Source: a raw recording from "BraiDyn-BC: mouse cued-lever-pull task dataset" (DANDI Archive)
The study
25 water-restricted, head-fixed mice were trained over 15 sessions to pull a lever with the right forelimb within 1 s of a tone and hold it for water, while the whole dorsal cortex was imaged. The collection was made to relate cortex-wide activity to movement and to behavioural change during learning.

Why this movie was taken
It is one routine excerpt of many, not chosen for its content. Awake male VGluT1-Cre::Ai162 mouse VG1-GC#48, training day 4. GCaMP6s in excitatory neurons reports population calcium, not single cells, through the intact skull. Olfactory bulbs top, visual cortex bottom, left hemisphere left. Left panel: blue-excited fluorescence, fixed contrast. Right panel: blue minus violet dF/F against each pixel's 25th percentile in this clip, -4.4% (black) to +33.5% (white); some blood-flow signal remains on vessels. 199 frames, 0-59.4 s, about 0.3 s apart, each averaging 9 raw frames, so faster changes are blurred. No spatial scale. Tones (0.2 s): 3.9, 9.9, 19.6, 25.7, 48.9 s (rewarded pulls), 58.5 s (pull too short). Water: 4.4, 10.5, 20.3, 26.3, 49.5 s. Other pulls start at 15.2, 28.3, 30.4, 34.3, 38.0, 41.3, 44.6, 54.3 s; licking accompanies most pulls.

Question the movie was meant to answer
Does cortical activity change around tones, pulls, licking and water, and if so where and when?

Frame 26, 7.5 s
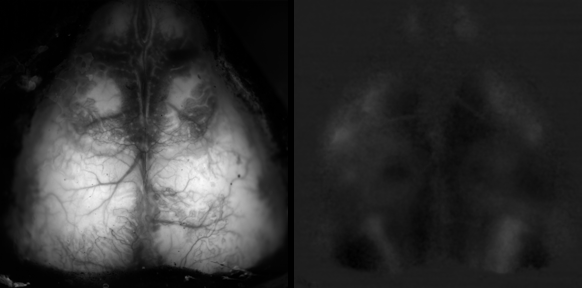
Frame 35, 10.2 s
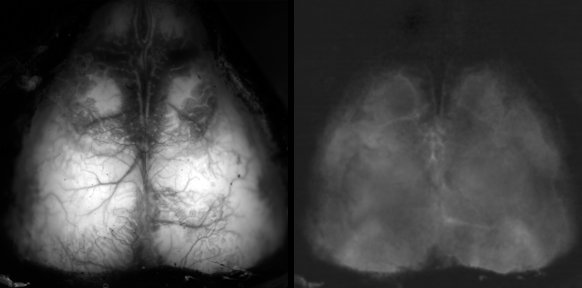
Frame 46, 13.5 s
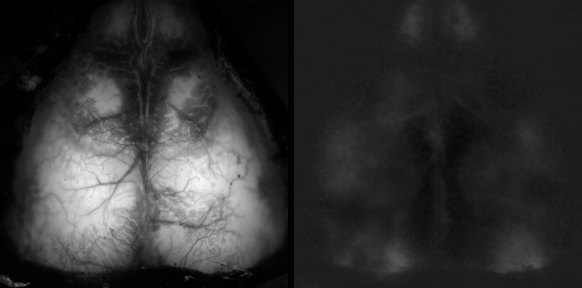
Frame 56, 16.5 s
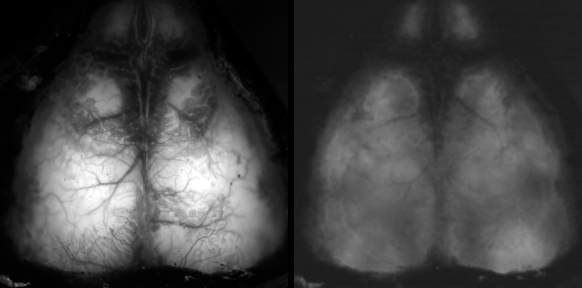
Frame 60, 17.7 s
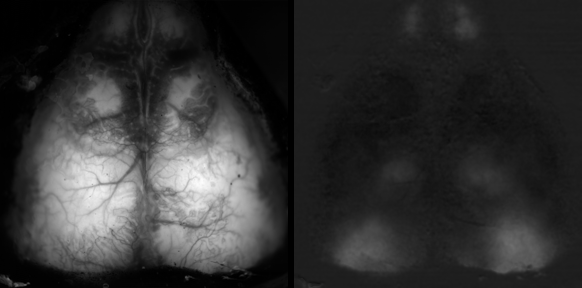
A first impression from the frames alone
The same paired areas are lowest at or before movement onset and among the last to stay active. Seen: compact, nearly mirror-image low spots appear at 3.3, 8.4, 15.0, 30.3 and 41.4 s, before or at the start of activation. Paired patches in about the same place outlast their surroundings at 17.7, 18.6, 42.3 and 55.8 s. Inference: this could be preparatory suppression of body-sensory cortex followed by postural feedback, for instance while the animal stands still and then shifts its weight. The low spots are focal, so a uniform blood-flow offset is a poor explanation, but the notes show that correction deepens some lows here.

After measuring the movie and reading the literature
Paired body-sense patches outlast frontal cortex activity
Two mirror-image spots in mouse cortex, probably sensing the hindlimbs and trunk, stand out more as cortical activity fades than as it builds, and fade later than frontal cortex in 62 of 71 measurable activity peaks, but a special quieting of these spots just before movement is not established.

What cannot be settled comes first. Whether these patches are hindlimb/trunk cortex, and whether posture drives them, was not testable: there is no touch map of the body, paw load or video here. The test for preparatory suppression, deeper dips late in stillness than in its middle, reached p below 0.05 in 0 of 6 movies in either signal.

What is seen: while this mouse sits still between pulls, two compact mirror-image spots in medial parietal/somatosensory cortex are dimmer than the tissue around them, and as activity fades they stay brighter than it. The low and bright centres lie within 4 px. The listed dips range from about one to five times the usual frame-to-frame change. Uncorrected blue has the same sign at the key frames, and motion and repeated frames are unlikely causes.

The claim I keep is about timing relative to frontal cortex. Over six movies from four mice, the patches reach half-decay after frontal cortex in 62 of 71 measurable peaks (65 of 73 in blue), and their contrast is higher on the fall than the rise of cortex-wide activity in 63 of 80 events (62 of 87 in blue). The fall-rise difference passes a circular-shift test in 5 of 6 movies corrected and 4 of 6 in blue.

Several results narrow this. In the main movie the delay behind immediate neighbours disappears in blue (8 of 15), visual cortex fades later, and correction roughly doubles the delay behind frontal cortex (0.52 against 0.27 s). Averaging nine raw frames makes sub-frame delays uncertain.

For the dips, 9 of 12 separated pulls show one in blue and a nominal p near 0.02 survives gain correction. But in blue they fill stillness: 56% of mid-quiet against 50% of last quiet frames. In three of five other movies late dips are more frequent, which keeps suppression possible. The violet channel rises 2-4% towards pulls and deepens the corrected dip.

The economical explanation is high movement gain plus a delay behind frontal cortex. A slow indicator after larger activity could mimic part of it.

The nearest paper opened is the source itself: upper-limb and nose sensory cortex outlasts secondary motor cortex, and its Fig. 7c may show these patches. Another lever-pull study describes cortical calcium falling 3-5 s before self-initiated pulls, with limb cortex generally most informative. What is left as new is small: a paired, probably hindlimb/trunk focus. Full sessions with paw load and stillness-matched controls would decide whether any suppression anticipates movement.

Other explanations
1. Active preparatory suppression, about 12%. For: main-movie nominal p about 0.02; late-quiet blue dips are more frequent than mid-quiet in 3 of 5 other movies (38 to 55%, 30 to 59%, 25 to 55%). Against: the main movie (56 vs 50%) and two others go the other way; late-minus-mid p below 0.05 in 0/6; no convincing pre-pull repeat. The tests are small (9-13 quiet bouts a movie), so this is not excluded.
2. Blood-flow correction: under 5% as whole cause, but it contributes. The violet estimate rises 2-4% towards pulls; late contrast -1.07 corrected, -0.62 blue; correction also lengthens the delay behind frontal cortex (0.52 vs 0.27 s) and produces the delay behind neighbours in the main movie.
3. GCaMP6s decay and high gain without any lag: about 12%. Half-decay was scaled to each peak, but slower indicator decay after larger or longer activity could mimic lateness.
4. Unrecorded body shifts: compatible with the main explanation, untested.
5. Motion, saturation or splice: unlikely (shift at most 0.05 px, no duplicates; right patch 4.4% saturated in the left panel, a check, which can blunt blue peaks).
6. Processing: averaging 9 raw frames (0.3 s) means delays below a frame are interpolations. Each pixel's 25th-percentile baseline sets the zero of the contrast, so a negative value is relative; fall-minus-rise and late-minus-mid are insensitive to that offset. A 60 s excerpt limits event counts.

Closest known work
PMC12307678 (opened, passages), nearest: same data; upper-limb and nose sensory cortex outlasts secondary motor cortex. Left as new: only the compact bilateral, probably hindlimb/trunk focus, and its low state in stillness.
PMC9671502 (opened, passages): self-initiated lever pulls in head-fixed mice are preceded by falling widefield calcium starting 3-5 s before and by fewer body movements; somatosensory-limb cortex was generally the most informative area. Single wavelength, no blood-flow correction. Same: calcium lower before a pull. Differs: areal signals over seconds; I found no compact paired spot or offset delay in the passages read.
PMC8285666 (abstract only): transient reduction in orofacial sensorimotor cortex before delayed licking; different area, cue-evoked.

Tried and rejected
Pure gain model: leaves a pre-pull residual in the main movie. Correction as only cause: blue has the same sign. Pre-pull specificity: nominal p near 0.02 not upheld by late-versus-mid-quiet (0/6 movies) or by pull-aligned repeats. My earlier statement that the patches lag their immediate neighbours is withdrawn for the main movie: 8/15 in blue. 'Last to stay active' rejected: visual cortex is later in the main movie. Checks were script errors. Literature searches 17, 19, 22, 23, 26, 28 gave no closer match by title and abstract, apart from the orofacial paper noted.

